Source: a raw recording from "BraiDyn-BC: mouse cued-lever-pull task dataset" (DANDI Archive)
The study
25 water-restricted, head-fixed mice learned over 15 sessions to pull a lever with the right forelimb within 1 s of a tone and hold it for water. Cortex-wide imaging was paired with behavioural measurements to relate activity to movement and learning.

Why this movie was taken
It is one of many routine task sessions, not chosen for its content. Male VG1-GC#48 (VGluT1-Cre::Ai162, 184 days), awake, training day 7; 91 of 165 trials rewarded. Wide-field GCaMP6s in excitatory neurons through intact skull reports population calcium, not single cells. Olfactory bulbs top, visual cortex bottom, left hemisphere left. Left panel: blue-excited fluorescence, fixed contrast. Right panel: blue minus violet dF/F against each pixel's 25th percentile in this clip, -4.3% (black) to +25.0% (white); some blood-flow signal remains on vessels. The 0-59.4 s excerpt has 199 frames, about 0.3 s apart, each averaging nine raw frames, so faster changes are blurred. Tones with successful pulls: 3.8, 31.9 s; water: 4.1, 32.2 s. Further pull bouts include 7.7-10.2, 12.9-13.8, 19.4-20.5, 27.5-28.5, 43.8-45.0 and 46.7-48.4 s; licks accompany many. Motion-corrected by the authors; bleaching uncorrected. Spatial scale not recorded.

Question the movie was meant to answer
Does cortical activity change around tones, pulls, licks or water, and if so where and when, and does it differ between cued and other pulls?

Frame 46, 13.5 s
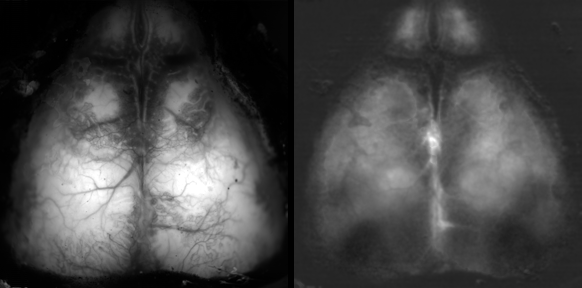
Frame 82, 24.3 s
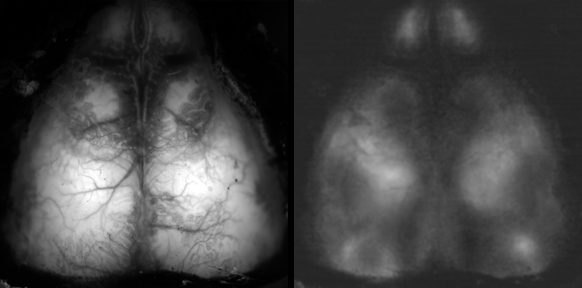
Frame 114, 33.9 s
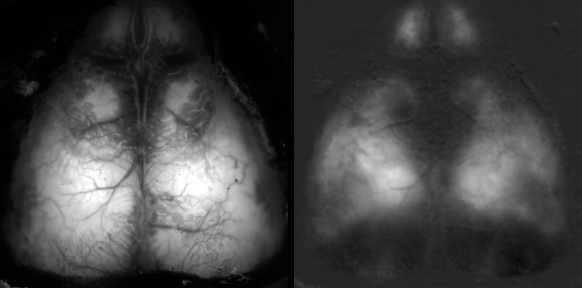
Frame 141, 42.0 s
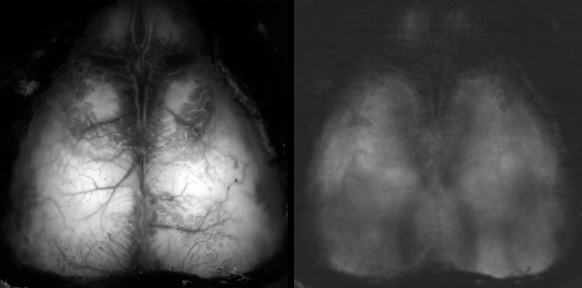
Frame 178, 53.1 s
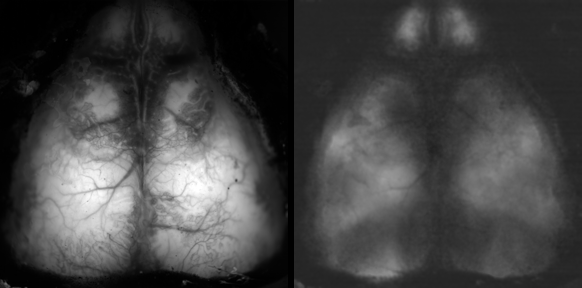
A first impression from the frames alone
Bilateral visual bursts begin between pull bouts and are followed shortly by a pull. Seen: visual cortex brightens on both sides at 12.3, 17.7, 27.3, 30.3, 36.0, 41.4, 43.5 and 54.0 s. At 30.3 and 54.3 s medial frontal cortex is also raised, while somatosensory-parietal cortex is low. My notes put the next pull 0.1-1.7 s later in all eight cases, cued or not. The background describes no visual stimulus. Inference: an eye movement, pupil-linked arousal change or preparatory state may precede self-paced pulls. Pulls are frequent and I noticed the pattern afterwards, so chance is a serious alternative.

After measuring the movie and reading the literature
Visual bursts fill pauses, not pull warnings
In one minute of recording from one mouse, eight brief bursts in both visual cortices were each followed by a lever pull within 1.7 seconds, but pulls follow 88% of all quiet moments in this clip that soon, and in four other clips only 5 of 14 bursts were, so there is no evidence that the bursts foretell a pull.

Two tests that could name the cause, eye video and darkness, cannot be run from this movie. What can be tested is whether the bursts are real and whether pulls follow them unusually soon.

They are real. All eight listed bursts brighten both visual cortices by 17-19 dF/F points in two frames while somatosensory cortex falls slightly; retrosplenial and medial frontal cortex rise less. Uncorrected fluorescence agrees (r 0.98), and image corners stay flat. A detector ignoring pulls found these eight and one at a tone. Nine-frame averaging blurs timing and could not create them; the fixed per-pixel baseline only shifts the zero. It does limit order: in three of eight, the bin contains or touches pull onset.

The delays are as stated, all within 1.7 s. Sliding bursts around the clip gives p=0.02, and random times in the same gaps give p=0.053. But 88% of quiet frames in this clip also have a pull within 1.7 s. Against quiet frames in the same gaps, p is 0.39-0.59 for cut-offs up to 5 and 0.23 at 7; matching time since the last bout instead gives p=0.13. Half of the 16 gaps have no listed burst and end in a pull after similar times. With eight events a weak lead is not excluded, and four of eight pulls within 0.6 s, against 32% of quiet frames, leans that way. The one-minute excerpt, chosen around pulls only seconds apart, is what makes a short delay almost unavoidable.

Elsewhere, 13 of 14 detected events in four clips share the map, but only 5 of 14 precede a pull within 1.7 s, with 6.8 expected. Nine of 14 fall in low somatosensory frames, so the quiet setting holds for 8 of 8 in this clip, not generally. The fifth clip gave no event at the standard threshold.

A tiny upward image shift accompanies 9 of 9 bursts. Simulated brightness-biased registration reproduces most of it (r 0.83-0.96, five movies). The authors registered on blue images, so it is probably a by-product; a small real movement remains possible.

The nearest paper opened, PMC9671502, decodes self-initiated pulls from cortex and finds visual cortex latest. Saccade responses, bilateral fluctuations and visual-retrosplenial co-activation are known; the burst rate here exceeds the reported 3.1 saccades a minute. The source passages read describe no such events.

Seen: bursts and delays. Not supported: a lead over pulls. Untested: cause.

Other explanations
(1) Pull preparation. For: 8 of 8 within 1.7 s, circular p=0.02, unmatched same-gap p=0.053. Against: matched p 0.13-0.59, 8 of 16 gaps burstless, 5 of 14 elsewhere. About 8%; a weak effect in eight events is not excluded. (2) Late rebound from the previous pull. For: bursts 1.0-2.4 s after bouts. Against: half of gaps have none. About 12%, not separable from quiet-state timing. Separately, as causes of the bursts themselves: (3) light reaching the eyes: flat image corners cannot exclude it; the authors shielded light; about 8% within the 15% for visual input. (4) Blood flow or subtraction: raw r 0.98 and fast rise; under 2%. (5) Motion: a 0.04-0.17 px upward shift at 9 of 9 bursts. My contrast-normalised registration gave no bias in simulation (under 0.006 px), but unnormalised correction of brightness-only frames reproduced the shift, r 0.83-0.96 in 5 of 5 movies tested. Slopes of 1.06-1.35 leave up to about a quarter of the shift unexplained, and the authors' exact settings were not run; a small accompanying movement is therefore not excluded. Motion creating the bursts, under 3%.

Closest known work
Nearest: PMC9671502 (opened, passages): widefield imaging before self-initiated lever pulls in mice; visual cortex decoded pulls latest, closest to movement. Same: self-paced pulls, dorsal cortex. Differs: decoding, not discrete bursts. PMC6510533 (opened, passages): bilateral ongoing fluctuations in a task, strongest near midline, no effect on detection behaviour; differs: not visual bursts in pull gaps. PMC12894671 (opened, passages): spontaneous 5-Hz bouts in V1 with retrosplenial cortex; differs: voltage imaging, rhythm unresolvable here. PMC9534749 and PMC10506534 (opened, passages): V1 responses to saccades in head-fixed mice; PMC9534749 gives 3.1 saccades a minute against 8-9 bursts in this minute, which weighs against a one-saccade-one-burst account; differs: cells, not maps. PMC11136495 (abstract only): activation motifs in behaving mice. Left as new: only the description of this burst map in these clips' pull gaps; ten searches, not exhaustive.

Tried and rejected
Circular shift (p=0.02) was not accepted alone, because it mainly tests whether bursts fall in pauses. A twitch at each burst was dropped as the leading idea after a check, though not fully excluded; script 21 failed and was redone as a check. Thresholds of 5, 7 and 9 gave no pull excess in any movie (its main-movie eight omit 41.4 s and include 31.8 s, so a check repeated the test on the named eight). In rec_16130685 one event at threshold 5 cannot be tested usefully. Two detected events lie at the very start of clips, with an incomplete baseline (0.3 s; 0.6 s had two earlier frames). Load-sensor values are 2 s means, too coarse. Not possible here: eye video, darkness, 30 Hz timing, whole sessions.

